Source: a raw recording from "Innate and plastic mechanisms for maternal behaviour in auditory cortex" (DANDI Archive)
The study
Mouse pups away from the nest emit ultrasonic distress calls, and virgin females can learn to retrieve them while co-housed with a mother and litter. The authors imaged calcium in excitatory or inhibitory neurons of the auditory cortex of female mice during pure tones, recorded pup calls and calls morphed to be faster or slower, asking how much of the cortex's sensitivity to calls is innate and how experience and oxytocin shape it.

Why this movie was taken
It belongs to the morphed-call recordings (changed interval between syllables) from a pup-experienced, co-housed C57BL/6 virgin female, mouse EV42, left auditory cortex, in vivo. Two-photon imaging of a calcium indicator (type not recorded) in excitatory neurons; a cell brightens as calcium rises with firing. The session label seems to name calls j1a (listed as non-prototypical) and 71b (prototypical), but sound times are not stored. One grey panel; 230 frames, about 0.256 s apart, 0 to 58.62 s, from raw frames 385-618 of 820. Running mean of 5 frames (1.3 s) blurs fast changes; 1.1 px smoothing; fixed contrast; enlarged 1.5-fold; no motion or bleaching correction. Fine flicker is photon noise. Scale not recorded; picture may be rotated or mirrored.

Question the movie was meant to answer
Do excitatory neurons in this field change brightness while tempo-morphed pup calls are played, and if so which cells, when and for how long?

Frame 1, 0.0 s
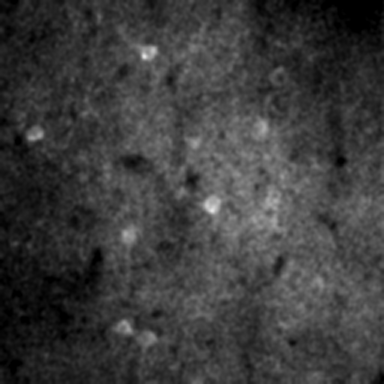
The excitatory neurons of this awake-or-anaesthetised (not stated) female's auditory cortex sit in a dense mesh of dendrites and axons, the neuropil, which forms the diffuse glow between cell bodies. When such a neuron fires, voltage-gated channels admit calcium, which binds the indicator and brightens the soma; pumps and buffers then clear it, typically over a second or so. Calls reach these cells through the thalamus and local circuits, with inhibition shaping when they fire. Changing the interval between syllables tests how tightly these neurons are tuned to call tempo. Experience with pups, probably aided by oxytocin, is thought to alter that tuning.

At this moment about eight somata stand out, including an adjacent pair and one especially bright cell near the middle of the field. A fainter cell is a ring, as expected when indicator fills the cytoplasm but is excluded from the nucleus. The compact dark gaps and short dark streaks are probably blood vessels, which carry no indicator. Many other neurons are probably present but too dim to separate from neuropil.

A single frame cannot tell firing from high indicator expression or resting calcium, so these bright cells are only a baseline; rises and falls in individual somata will reveal activity.

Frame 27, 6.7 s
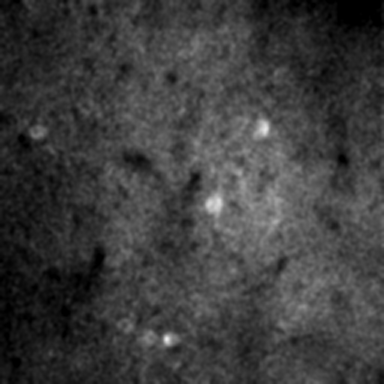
Different excitatory neurons take turns being active here, rather than the whole population firing together. The neuron at the far top stays bright to 1.0 s, then nearly vanishes by 2.3 s, while the one below and to the side of the central cell has faded by then too. Nearby vessels hardly change over that step, so these are probably calcium transients ending as pumps clear the ion, not cells leaving focus. One member of the adjacent pair dims more gradually.

By 6.7 s a third soma beside that pair, only faintly visible before, has become one of the brightest, and the neuron above and to the side of the central cell has also brightened, both mostly after 5.6 s. This suggests new firing. The central cell stays bright throughout, so sustained activity or strong indicator expression remain possible.

Vessel outlines shift slightly later on, so a small focal change may contribute to the far-side soma becoming a ring. Sparse activity is common in auditory cortex; without sound times, these changes could be call-evoked or spontaneous.

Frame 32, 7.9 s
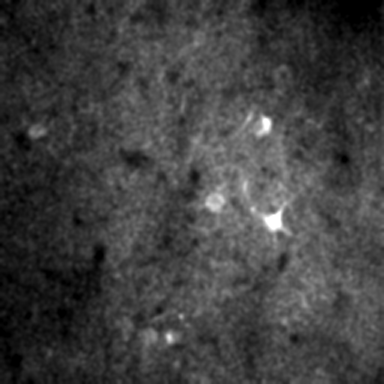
A neuron diagonally beyond the central cell, until now lost in the neuropil, becomes the brightest in the field, probably through a strong burst of firing. Its soma emerges at 7.2 s and brightens most steeply by 7.7 s, though the 1.3 s averaging hides the true onset. Several short dendrites light up with it; in cortical neurons, spikes travelling back from the soma open calcium channels in the proximal dendrites. The soma has no dark nucleus, perhaps because its signal saturates the display.

A second process, arcing toward the central cell, brightens from 6.9 s, slightly before this soma, so its owner is uncertain. The neuron that brightened earlier, above the central cell, rises to the display limit as a process beside it appears.

The neuropil pattern changes slightly here and the central cell becomes more ring-like, so a small movement through focus may contribute. A constantly bright neuron drifting into view is unlikely, because this cell stays dark in another recording of the same field and flares from darkness, with its dendrites, in a third. Fading with stable vessels would favour firing further.

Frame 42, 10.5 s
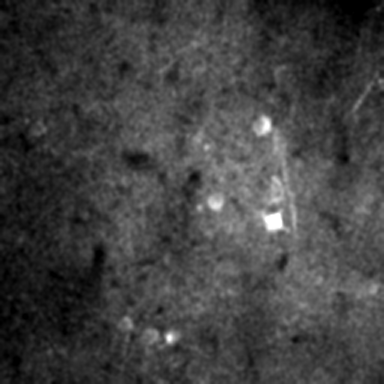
The brightest neuron keeps its soma at the display limit for the whole 2.6 s, yet its dendrites and the arcing process fade, mostly between 8.7 and 9.2 s. Thin dendrites can clear calcium faster than a soma because they have more membrane per volume. Meanwhile the newest member of the lower group climbs to its own peak at 9.2 s and then starts to fall, probably a burst followed by clearance.

A long, thin pair of processes running from beside the upper neuron past the bright soma is faint from 8.4 s and sharp by 10.5 s, and another process appears near the field's edge from 9.7 s. In two other recordings of this field, the long process brightens together with a tapered soma beside the upper neuron, so it is probably that cell's dendrite filling with calcium. A dim, irregular ring, possibly a neighbouring soma, also resolves beside the bright cell.

The neuropil pattern shifts slightly around 9 s and the central cell loses its ring, so a small movement through focus may help the thin dendrites vanish. That would not readily explain a soma that stays saturated. The far-side soma's fading remains ambiguous.

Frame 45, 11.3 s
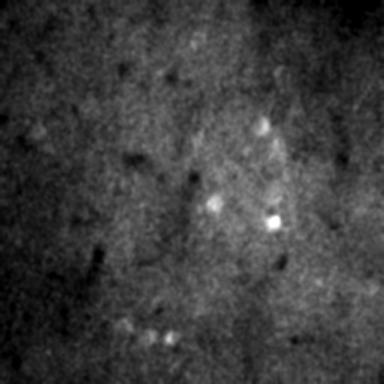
Calcium falls together in several cells and their processes, probably as a short spell of shared activity ends. The diffuse neuropil glow, which pools the activity of many axons and dendrites (PMC5519560), drops from its high near 10 s. Over the same second the upper neuron and the bright end member of the lower group dim, the long pair of processes breaks up by 11.0 s and is nearly gone at 11.3 s, and the process near the field's edge fades in step.

The brightest neuron loses its corner processes and its saturated core shrinks while the soma itself stays bright, as expected if thin dendrites clear calcium first. The small bright spot beside the central neuron and most of the dim ring next to the brightest cell also fade.

Vessels stay about as dark as before, but the neuropil pattern still varies slightly, so a small movement may add to the loss of the thinnest processes. The central cell persists, and a faint patch, possibly a soma, emerges at the far top. None of these changes can be credited to a call, and the 1.3 s averaging makes what may be a quick fall look gradual.

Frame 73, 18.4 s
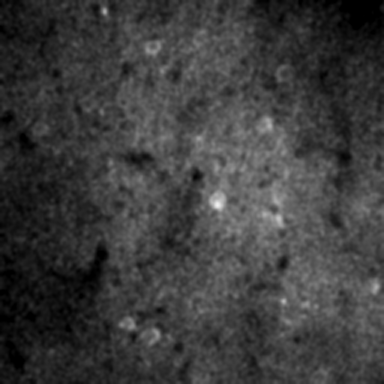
The brightest neuron loses nearly all its signal, most steeply between 11.8 and 13.6 s. The bright end member of the lower group continues the fall it began before and is almost lost by 13.6 s, while its two neighbours and the central neuron persist. Such selective fading, with the vessels still as dark, fits calcium clearance after firing and supports the burst reading. The fall takes about 2 s, so a few further spikes may have slowed it.

Other cells take over briefly. A neuron at the lower edge brightens to a peak near 13.8 s and is fainter by 15 s, then a soma at the side edge of the field peaks near 16 s. Each lasts under 2 s, as expected of a short burst. The central neuron, persistent throughout, is better explained by high expression or resting calcium.

By 18.4 s the plane has probably moved a little: the neuropil pattern changes near 15 s, vessels and persistent somata are displaced together, the lower pair becomes ring-like, and new rings resolve in the upper field, showing dark nuclei. The small bright remnants at the formerly brightest neuron may be its processes. No call can be assigned to any change.

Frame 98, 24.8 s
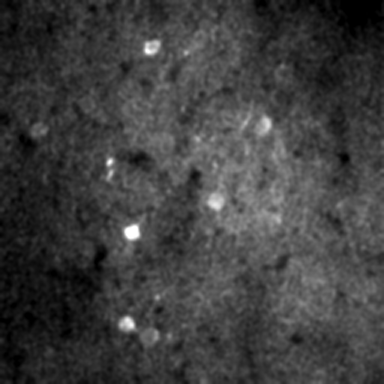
Two distant excitatory neurons fire over overlapping seconds, though not in step. The end member of the lower pair starts brightening just after 18.4 s and is already bright by 20.2 s; the upper neuron follows from about 19.8 s. Both are strongest between 22 and 22.8 s and dimmer by 23.8 s, while the central neuron and main vessels stay similar, so calcium clearance explains the fall better than loss of focus. The lower cell then brightens again by 24.8 s. Shared input could align the peaks, but so could chance.

A third neuron, between the central cell and the branched vessel, then takes over. Its soma is faint at 22.8 s and reaches the display limit by 24.8 s, most of the rise coming in the last second, as expected of a strong burst. Two bright spots sharpen with it some distance away; they often brighten with this cell in other recordings of the field, so they may be its own processes or those of a partner.

The far-top neuron, undetectable at 22 s, becomes a bright ring in place by 24.6 s, probably through firing. The thin processes crossing nearby at 20.5–21.5 s are probably active as well. The branched vessel narrows slightly at 24.8 s, so some movement cannot be excluded.

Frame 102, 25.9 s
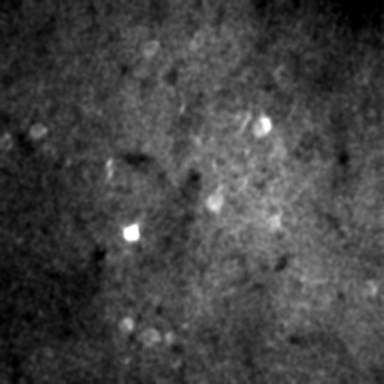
Firing is probably passing between excitatory neurons again. The far-top neuron loses most of its signal in steady steps from 24.8 to 25.9 s, yet its faint ring stays in place at about the same size. Calcium clearance explains that better than loss of focus and strengthens the firing reading of its earlier rise. The end member of the lower pair also dims over this second, while its neighbour holds.

The upper neuron brightens again, mostly after 25.3 s and about 3 s after its previous peak, suggesting a second bout of firing. The rise is strongest on one side of its soma, perhaps because the nucleus lies off-centre or another cell overlaps. The neuron near the branched vessel stays at the display limit, so its calcium may be rising or falling unseen.

The soma at the field's edge begins to brighten too, which fits new firing in more than one place. The two bright spots merge into a dim streak and a short process sharpens beside the central neuron; with the branched vessel still narrow, a small focal shift may contribute to these thin structures. Without sound times, a second response to a call remains a guess.

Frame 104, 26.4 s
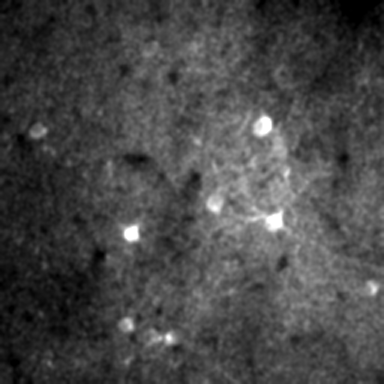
A coordinated burst of activity begins. The neuron just beyond the central cell, probably the same one that dominated the field around 8–11 s, fires strongly again: its soma, faint at 25.9 s, is clearly brighter by 26.1 s and at the display limit by 26.4 s. A forked process pointing toward the central cell brightens with it, consistent with spikes raising calcium in proximal dendrites. The vessel just below hardly changes, so this recurrence strengthens the burst reading of its first appearance.

Over the same half second the small end member of the lower group and the soma at the field's edge brighten steeply, the upper neuron stays at the display limit, and the neuropil glow rises across the field. Neuropil pools the activity of many axons and dendrites (PMC5519560), so more cells probably take part than the few somata in view.

Near-simultaneous rises suggest shared input, which could be a call, a self-generated network event or arousal; the sound times needed to choose are missing. Movement explains the event poorly, because somata brighten in place and the fine neuropil pattern largely holds. The averaging also spreads a sudden onset across these frames.

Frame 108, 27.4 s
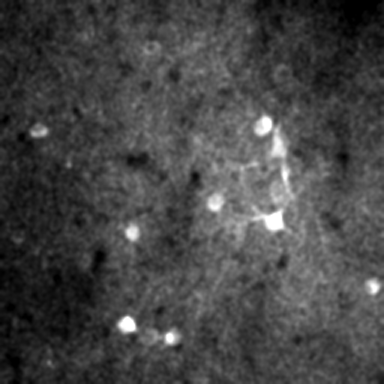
The coordinated burst reaches its height. About half of the somata that can be followed are now well above their resting brightness, and the neuropil glow has just peaked, near 26.9 s. In the lower group, the soma at the opposite end from the small bright one brightens steeply to the display limit, as expected if calcium accumulates over repeated spikes. The edge soma peaks near 27.1 s, and the upper neuron and the neuron beyond the central cell stay saturated.

The neuron near the branched vessel, saturated since 24.8 s, instead falls visibly, most steeply after 27.1 s. Its soma stays in place, so calcium clearance is likely. One cell declining while its neighbours climb argues against a uniform change in brightness.

Between the upper neuron and the neuron beyond the central cell, a tapered body and an aligned process sharpen steadily from 26.6 s, with a dim rounded soma beside them. The same body and process brighten together in two other recordings of this field, so they are probably a pyramidal cell and its dendrite joining the event. What recruited these cells, a call or the network itself, cannot be told without sound times.

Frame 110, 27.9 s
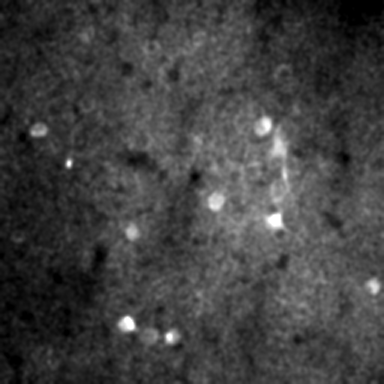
The coordinated burst starts to subside. The neuropil glow is falling, and the neuron beyond the central cell loses its forked process in two steps while its soma stays bright with a smaller saturated core, as expected if thin dendrites clear calcium first. The tapered body and aligned process near the upper neuron begin to dim, and the rounded soma between them shows as a clearer ring against the fading background. Both end members of the lower group have just passed their peaks.

The neuron near the branched vessel keeps fading at the same position, less than a second after its decline began. The vessel beside it changes little, so clearance after firing remains its best explanation.

Against this dimming, a small compact spot near the far-side soma brightens at each step. It is much smaller than the somata, so it is probably a process seen end-on, filling with calcium; the cap of a cell entering focus is less likely, because the surrounding neuropil pattern and vessels stay the same. The central neuron persists, looking slightly fuller. No change can be tied to a call.

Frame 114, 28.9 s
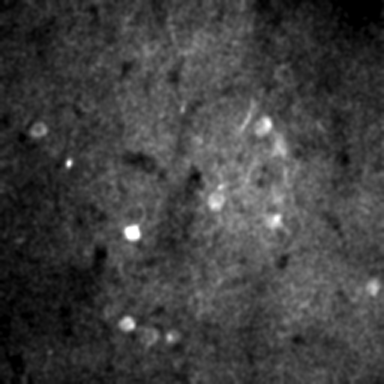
The excitatory neuron near the branched vessel probably fires a second burst, cutting short the calcium clearance seen up to 27.9 s. Its soma begins to recover by 28.2 s, rises most steeply to 28.4 s and is saturated at 28.7–28.9 s, without moving and with the vessel beside it largely unchanged. Such a gradual rise is what the averaging would make of a sudden onset. A thin, curved process resolves next to it from 28.4 s; it could be this cell's dendrite filling with calcium, or part of a neighbour.

Meanwhile both end members of the lower group and the neuron beyond the central cell fade steadily, fitting clearance after the shared burst. The compact spot near the far-side soma peaks near 28.4 s and begins to fade, so it behaves like a brief calcium transient in a process.

A streak sharpens beside the upper neuron and a spot appears next to the central cell. The fine neuropil pattern does not change noticeably, so these are probably active processes, although structures this thin could also appear with a very small focal change. The second burst comes about 4 s after the first saturation, but without sound times, repeated call responses remain a guess.

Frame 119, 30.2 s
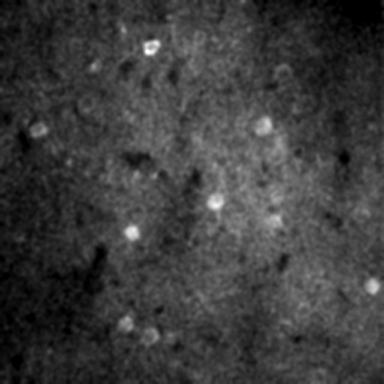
The far-top neuron probably fires again as activity elsewhere declines. Probably the same cell that faded by 25.9 s, it goes from barely visible at 28.9 s to a bright ring around a dark nucleus at 30.2 s, in even steps that the averaging would make of a sudden onset. The ring returns at the same place as in its earlier bright phases, and the cell also flares transiently in another recording of this field, so calcium entry explains it best. The edge soma brightens a second time, strongest near 29.7 s, then starts to fade.

Over the same frames the streak by the upper neuron, the compact spot near the far-side soma and the spot beside the central neuron fade. The neuron near the branched vessel drops from saturation and the lower end members dim further in place, fitting continued calcium clearance.

A few small dark gaps below the far-top neuron and the vessel beside the far-side soma become more distinct, so a slight local movement may add to the ring's clarity. The neuropil pattern over the whole field barely changes, however, so a plane shift is unlikely to be the main cause. None of this can be tied to a call.

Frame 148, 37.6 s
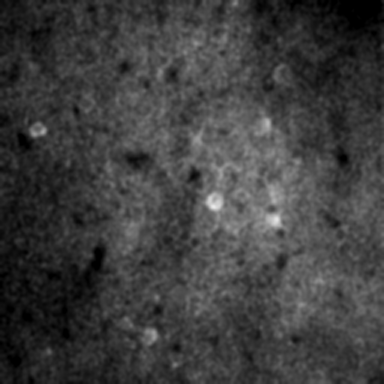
The excitatory neuron near the branched vessel probably fires a third burst, then falls quiet. Its soma dims by 31.5 s, just reaches the display limit again at 32.8 s, weaker than before, is faint by 33.8 s and has sunk to a diffuse patch by 35.1 s. It stays in place beside a largely unchanged vessel, so calcium entry and clearance explain this best. Its bright phases are now about 4 s apart (24.8, 28.8 and 32.8 s), which would suit a repeating input such as a call or an intrinsic slow rhythm. The same cell also fires repeated bursts about 4 s apart in a recording of this field made with pure tones, so such spacing does not by itself point to morphed calls. No comparable fourth burst is seen by 37.6 s.

The edge soma fades steadily and is lost by 35.1 s, and one of the lower pair nearly disappears while its neighbour persists, consistent with clearance. The neuron beyond the central cell, dim since 31.5 s, brightens again by 37.6 s, probably through renewed firing, and the far-side soma brightens with it. The far-top neuron loses its strong signal by about 31.5 s and shows only a brief, weak return near 35 s. Few somata are active at any moment between 34 and 37 s.

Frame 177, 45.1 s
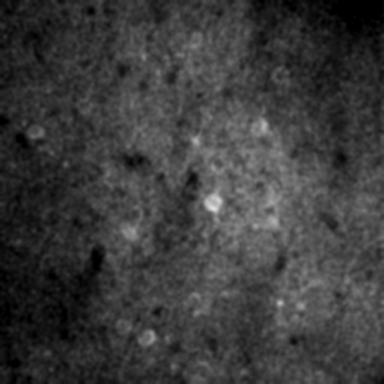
Activity passes from the neuron beyond the central cell to others. The first cell continues the rise begun by 37.6 s and is at the display limit from about 38.4 to 40.7 s. It then falls over roughly 2 s to a faint patch by 42.8 s, while the central neuron stays bright in place, so firing followed by calcium clearance explains this best.

As it fades, the neuron near the branched vessel, invisible at 41.5 s, returns as a soma by 42.5 s, peaks near 43.0 s and has faded by 44.8 s. This fourth, weaker activation comes about 10 s after the third, which counts against a steady 4 s rhythm. The upper neuron fills from a crescent at 41.5 s to its brightest at 43.0–43.8 s, then dims.

The far-side and edge somata also brighten slightly around 43 s, and the neuropil glow rises by a small amount across the field. With the fine neuropil pattern and vessels little changed, a small shared event is more likely than refocusing, weaker than the one at 26–27 s. Whether a call was involved remains unknown.

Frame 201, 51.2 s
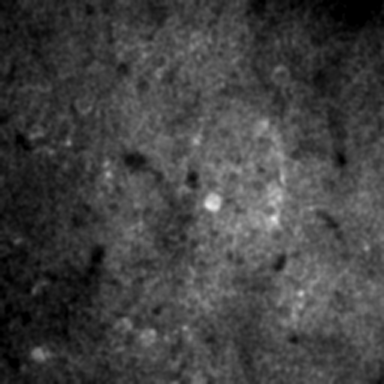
The excitatory population passes through a few quiet seconds after two transients end. First, the neuron near the branched vessel fires once more: having faded by 44.8 s, it brightens to a second weak peak at 46.1 s, about 3 s after the last, and is faint again by 46.8 s. The two spots that sharpened with its first burst flare with it. The central neuron and nearby vessels stay in place, so calcium entry and clearance explain this best. A ring-shaped soma near the far-side cell emerges by 46.1 s, is brightest at 47.1 s and is faint again by 48.1 s, probably after brief firing. The upper neuron declines more slowly.

From about 50 s activity resumes. A soma beyond the lower group, barely visible at 50.2 s, becomes conspicuous by 51.2 s, a bright patch sharpens at the neuron beyond the central cell with a long process nearby, and the neuropil glow rises across much of the field. The fine neuropil pattern stays the same, so these are probably calcium rises in several cells and their processes rather than a focal shift. No call can be assigned.

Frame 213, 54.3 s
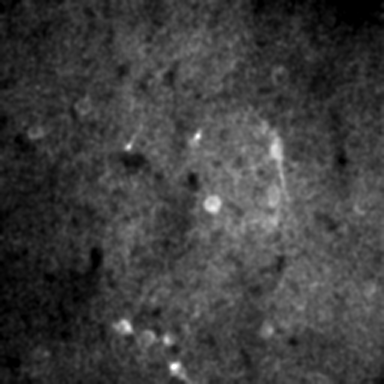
Two sets of excitatory neurons probably become active in turn. First, the tapered neuron seen around 27 s beside the upper cell returns: its soma emerges at 51.7 s, is brightest around 53.5 s and has begun to dim by 54.3 s. Its long process follows the same course. The tapered shape and aligned process suggest a pyramidal cell and its dendrite, which fits its recruitment in the earlier shared burst.

From 53.2 s, both end members of the lower group and a different neuron at the lower edge, with a short process, brighten together through 54.3 s. Their onsets fall in the same frame, while their middle neighbour remains a modest ring and the central neuron holds steady, so synchronous firing from shared input explains this best.

The soma beyond the lower group peaks near 51.5 s and has faded by 53.2 s, probably another brief transient, and a process from the neuron beyond the central cell sharpens and fades. Two compact spots, one with a thin tail, appear abruptly at 54.3 s, far apart but together; they are probably processes filling with calcium, since vessels and the fine neuropil pattern hold. Without sound times, a call remains only one possible trigger.

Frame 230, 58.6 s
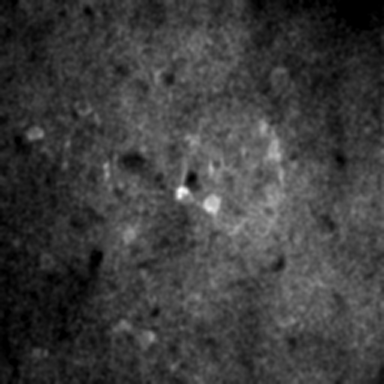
Most recently active neurons fall quiet, then a neuron squeezed between a vessel and the central cell probably starts firing. Its soma, barely hinted at by 57.1 s, is visible by 57.9 s and bright by 58.6 s, with a thin process beside the vessel brightening too, as expected if spikes carry calcium into a dendrite. The central cell and vessel stay put, and the same soma flares in another recording of this field, so firing is more likely than refocusing. The neuron near the branched vessel and its two companion spots also begin to recover. The movie ends before clearance could be seen.

Earlier, the tapered neuron and its process fade together by 55.8 s, fitting calcium clearance; a faint version returns at the end. The lower group's end members and the lower-edge neuron dim sharply together by 55.0 s while their middle neighbour holds, so they share their offset as well as their onset, which supports common drive. The two compact spots persist slightly longer and vanish by 55.8 s, about 1.5 s after they appeared, as brief transients in processes would.

Overall, individual neurons changed for about one to several seconds, but none can be tied to a call.

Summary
Excitatory neurons of auditory cortex receive sound through thalamus and local circuits. Spikes admit calcium, which brightens the soma and sometimes its dendrites, and pumps then clear it. Here usually zero to four of about sixteen followed somata were active at once, with changing membership. The neuron beyond the central cell was saturated from about 7.7 to 12 s, faded by 13.8 s, and returned at 26.4–28.7 and 38.4–40.7 s. The neuron near the branched vessel flared around 24.8, 28.8 and 32.8 s, then more weakly at 43.0 and 46.1 s. The far-top neuron was bright near 0.8, 24.6 and 30.5 s. At 26–29 s eight or nine somata were bright together, and the neuropil glow peaked at 26.9 s. The tapered neuron and its dendrite were active around 27 and 53.5 s, three lower cells rose and fell together at 53.2–55 s, and another neuron brightened as the movie ended. The central neuron stayed steadily bright here, probably through high expression or resting calcium, though it flares in other recordings of this field. A small movement of the tissue is likely between about 5 and 16 s; after that the neuropil pattern and vessels held nearly constant, so most later changes are probably calcium.

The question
The movie answers this partly. Individual excitatory neurons do change brightness, for about one to several seconds. The best cases are somata that changed in place beside stable vessels: the neuron near the branched vessel (five bright phases from 24.8 to 46.1 s), the neuron beyond the central cell (26–29 and 37.4–42 s), and the upper neuron (brightest around 22.5, 26.6 and 43.3 s). Whether calls drove these changes, or tempo mattered, is not answered: sound times are missing and the 1.3 s averaging hides onsets. Several of the same cells also flare in a recording of this field made with pure tones, so such activity is not specific to morphed calls. Spontaneous firing remains equally possible.

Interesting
1. At 26–29 s up to nine of sixteen followed somata were active together with the strongest neuropil rise. Shifting each cell's trace independently in time gave as many only about twice in a thousand trials, so I am fairly sure of the clustering, though not of its cause. Ongoing activity in awake mouse auditory cortex alternates between quiet and busier periods, with ensembles of very variable size, even without sound (PMC6737089); a call or arousal could also be responsible. Traces aligned to sound, pupil and running could separate these.

2. The neuron near the branched vessel had three bright phases about 4 s apart, then two weaker ones 3 s apart after a 10 s gap. This could mean repeated input, intrinsic bursting or chance. I am confident of the phases but not of a rhythm, and similar spacing during tones argues against a code for call tempo. Many trials with jittered call timing, plus silent trials, would test it.

3. In the lower group, both end members rose and fell together (26–28 and 53–55 s) while the middle cell stayed a modest ring, and the middle cell flares alone in the tone recording. Neighbours probably receive different inputs; nearby neurons in mouse auditory cortex can prefer different frequencies (PMC7331716). My confidence is moderate. Measuring tempo and frequency tuning of each cell would test it.

